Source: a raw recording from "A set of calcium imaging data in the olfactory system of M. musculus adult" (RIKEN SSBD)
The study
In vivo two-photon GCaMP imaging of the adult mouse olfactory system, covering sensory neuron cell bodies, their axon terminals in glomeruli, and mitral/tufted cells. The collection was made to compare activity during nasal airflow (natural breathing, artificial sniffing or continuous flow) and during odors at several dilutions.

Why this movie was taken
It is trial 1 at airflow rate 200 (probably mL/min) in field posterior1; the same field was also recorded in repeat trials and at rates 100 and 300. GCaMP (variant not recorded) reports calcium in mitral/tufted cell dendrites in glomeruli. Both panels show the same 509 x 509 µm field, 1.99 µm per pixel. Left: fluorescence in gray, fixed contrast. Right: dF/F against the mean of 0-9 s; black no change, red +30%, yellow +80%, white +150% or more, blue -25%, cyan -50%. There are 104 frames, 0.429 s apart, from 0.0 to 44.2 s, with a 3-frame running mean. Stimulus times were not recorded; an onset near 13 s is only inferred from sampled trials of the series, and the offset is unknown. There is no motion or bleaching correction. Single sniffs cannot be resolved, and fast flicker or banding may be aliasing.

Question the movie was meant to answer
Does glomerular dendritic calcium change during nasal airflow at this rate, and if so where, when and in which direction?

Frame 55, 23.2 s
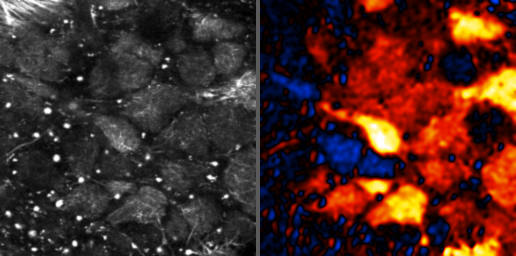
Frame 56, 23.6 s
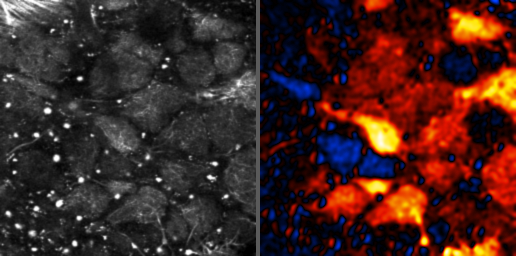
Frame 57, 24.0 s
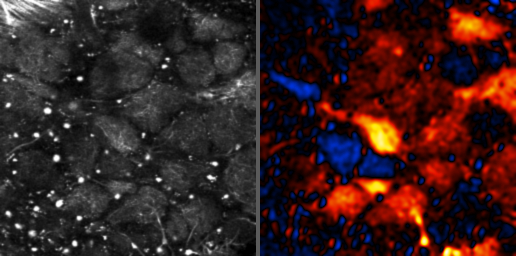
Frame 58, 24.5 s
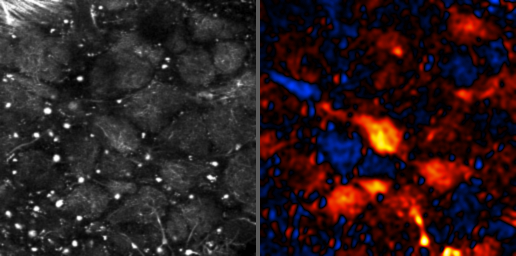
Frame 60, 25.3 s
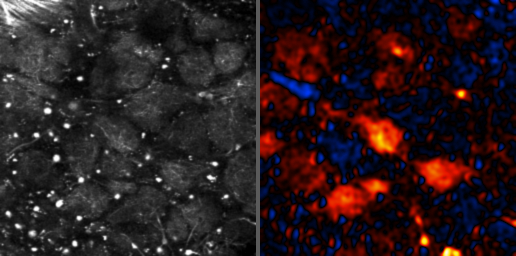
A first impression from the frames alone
A single cell reactivates just as its own glomerulus loses calcium. Seen: the process and body climb from about +65% to about +130% while the tuft they enter falls towards baseline, then fade by 26.6 s. The notes report the same timing in three repeats. Inference: an off-like response by an external tufted cell, through release from inhibition or rebound. A dying tuft whose member cell gains calcium shows that glomerular means can hide cell-specific coding.

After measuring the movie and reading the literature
One cell bursts as its glomerulus switches off
As a roughly ten-second airflow response in a mouse's smell centre ends, one small cell brightens again for about two seconds while the knot of nerve endings it feeds goes dark, in all six recordings checked of one field.

What could not be tested comes first. No valve times exist and flow duration does not appear to vary, so 'at offset' cannot be told from 'about ten seconds after onset'. Cause and cell type are also untested. This is one cell in one field.

What is seen is firm. A pear-shaped cell of roughly 10-14 µm below a large glomerulus sends one process into it. The glomerulus rises at once; the soma follows 0.7-0.9 s later. Near 23 s most glomeruli fall. Between frames 54 and 58 the tuft drops from +162% to +37% while the soma climbs from +141% to +286%; by frame 64 the cell is at rest. Body, process and fine branches stay bright as the tuft dims, so the cell probably belongs to that glomerulus.

The soma peaks at frame 57 or 58 in six of six movies: four at rate 200, one at 300, one, weaker, at 100. In the 200 trials the burst is at least 1.31 against 0.39 or less in sham windows; at rate 100 it is 0.73 against 0.29. At rate 300 it is 1.60 against 0.77, a thinner margin. Drift is at most 0.2 pixel in these frames and a bright neighbour is flat; the background on one side rises slowly, by roughly a tenth to a fifth of the soma's gain. Frame averaging and smoothing blur timing but would not turn a fall into a rise. A pure focus shift is unlikely, not excluded.

The first reader proposed release from inhibition or rebound in an external tufted cell. Off-like timing is supported; mechanism and cell type are not tested. At rate 100 the tuft fell from +315% to +40% during the response without a burst, so a large loss of tuft calcium is not enough. I first took this to point to other glomeruli. A further test does not bear that out: they had adapted as much (18% of peak, against 13% in the tuft) and both fell further at the burst. Release from inhibition, a pressure transient and a timed event all remain. A few other sites also rise at this time, so the cell is the clearest case, not the only one.

The nearest paper opened, PMC3578271, already describes juxtaglomerular OFF cells and rebound for odors, with the duration test missing here. OFF-like M/T cells (PMC6397952) and diverse sister cells (PMC5890244) are also known. Left as new is an airflow-ON glomerulus with one member cell rising as its tuft falls. The probable source, Iwata et al. 2017, is known only from citations and was not read. I class it as a reproducible new case of a known kind.

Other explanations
(1) Motion, focus shift or bleed-through: against, flat bright neighbour, shifts of 0.2 px or less, sign opposite to the tuft, 6/6 timing; for, a small slow background rise on one side of the soma, and pure z-shift cannot be excluded in one plane. About 4%. (2) Pressure or mechanosensory transient at flow offset: for, time-locked, and other sites also rise then ((137,50), (50,163), modestly the top-left glomerulus); against, its own tuft mean shows no offset rise. About 20%. (3) Depolarisation block, the cell passing back through its firing range: against, at rate 100 the large early fall in drive gave no burst and the burst came from a plateau of 0.3 (one trial). About 10%. (4) Event fixed about 10 s after onset: not excluded, duration constant. About 10%. (5) Chance spontaneous burst: against, 6/6 timing; under 1%. Rate 300 does show a plateau fluctuation of 0.77 and a late sham of 0.70, so the cell is not otherwise silent. (6) A passing cell not belonging to this glomerulus: against, branches within the tuft; no 3D stack. About 10%. Rivals 4 and 6 overlap with the mechanisms, so the figures do not sum to 100%.

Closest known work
Nearest: PMC3578271 (opened), in vivo calcium imaging of mouse juxtaglomerular neurons. OFF cells give a transient rise at odor offset, proved with three stimulus durations (3% of responding cells); odor-inhibited cells resume firing and 4/7 show a post-stimulus rebound. Same: cell layer, offset-timed transient, rebound idea. Different: odor not airflow, bulk dye not M/T-targeted GCaMP; in the passages read, no ON-plus-OFF cell traced into a tuft that falls as the cell rises. What is left as new is that combination, in one cell. Their duration test is the one missing here. PMC6397952 (opened): M/T cells selective for concentration decrements; spikes, no parent glomerulus imaged. PMC5890244 (opened): sister M/T cells differ in timing and sign; odors, no offset burst in the passages read. PMC8059884 (opened): suppression in M/T cells mostly mirrors glutamate input, which counts against assuming inhibition. PMC4219419 (opened): tufted cells have fast on/off kinetics, unlike this cell. PMC7378796 (opened): sniff-locking and GCaMP6f kinetics. PMC8664379 (opened): passages matched to my terms gave only a reference title. PMC6620393 and PMC6597857: search results only, not opened.

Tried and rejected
Against my reading: (a) I had argued from rate 100 that activity elsewhere, not the cell's own tuft, triggers the burst; the field measurement does not support it (others 18% of peak at f52, tuft 13%, both falling further at offset), so it is withdrawn. (b) At rate 300 a plateau rise of 0.77 and a late sham of 0.70 reach about half the burst. (c) Background left of the soma rises slowly during the burst. (d) Plateau ripples looked antiphase between soma and tuft but correlations were inconsistent (-0.80 to +0.16), possibly sniff aliasing; dropped. (e) The cell is not the only offset-active element: a field search also found (201,94), (137,50) and (50,163), though the soma and process formed the largest blobs. The dot at (201,94) rises before offset at rate 100 and again late in some trials, so it is not a clean offset site. (f) The late-time sham of that search had a lower 99.9th percentile (0.36 vs 0.67) but a single maximum of 3.77, above the soma's 1.50, with edge pixels not excluded, so I rely on repeats, not that map. Depolarisation block disfavoured by rate 100. First script failed on an import. Processing: a 3-frame mean, light smoothing and a single plane blur timing by about half a second and could mix cell and tuft, but averaging a falling signal cannot make a rise of this size, and the gray panel (no baseline division) shows it directly.

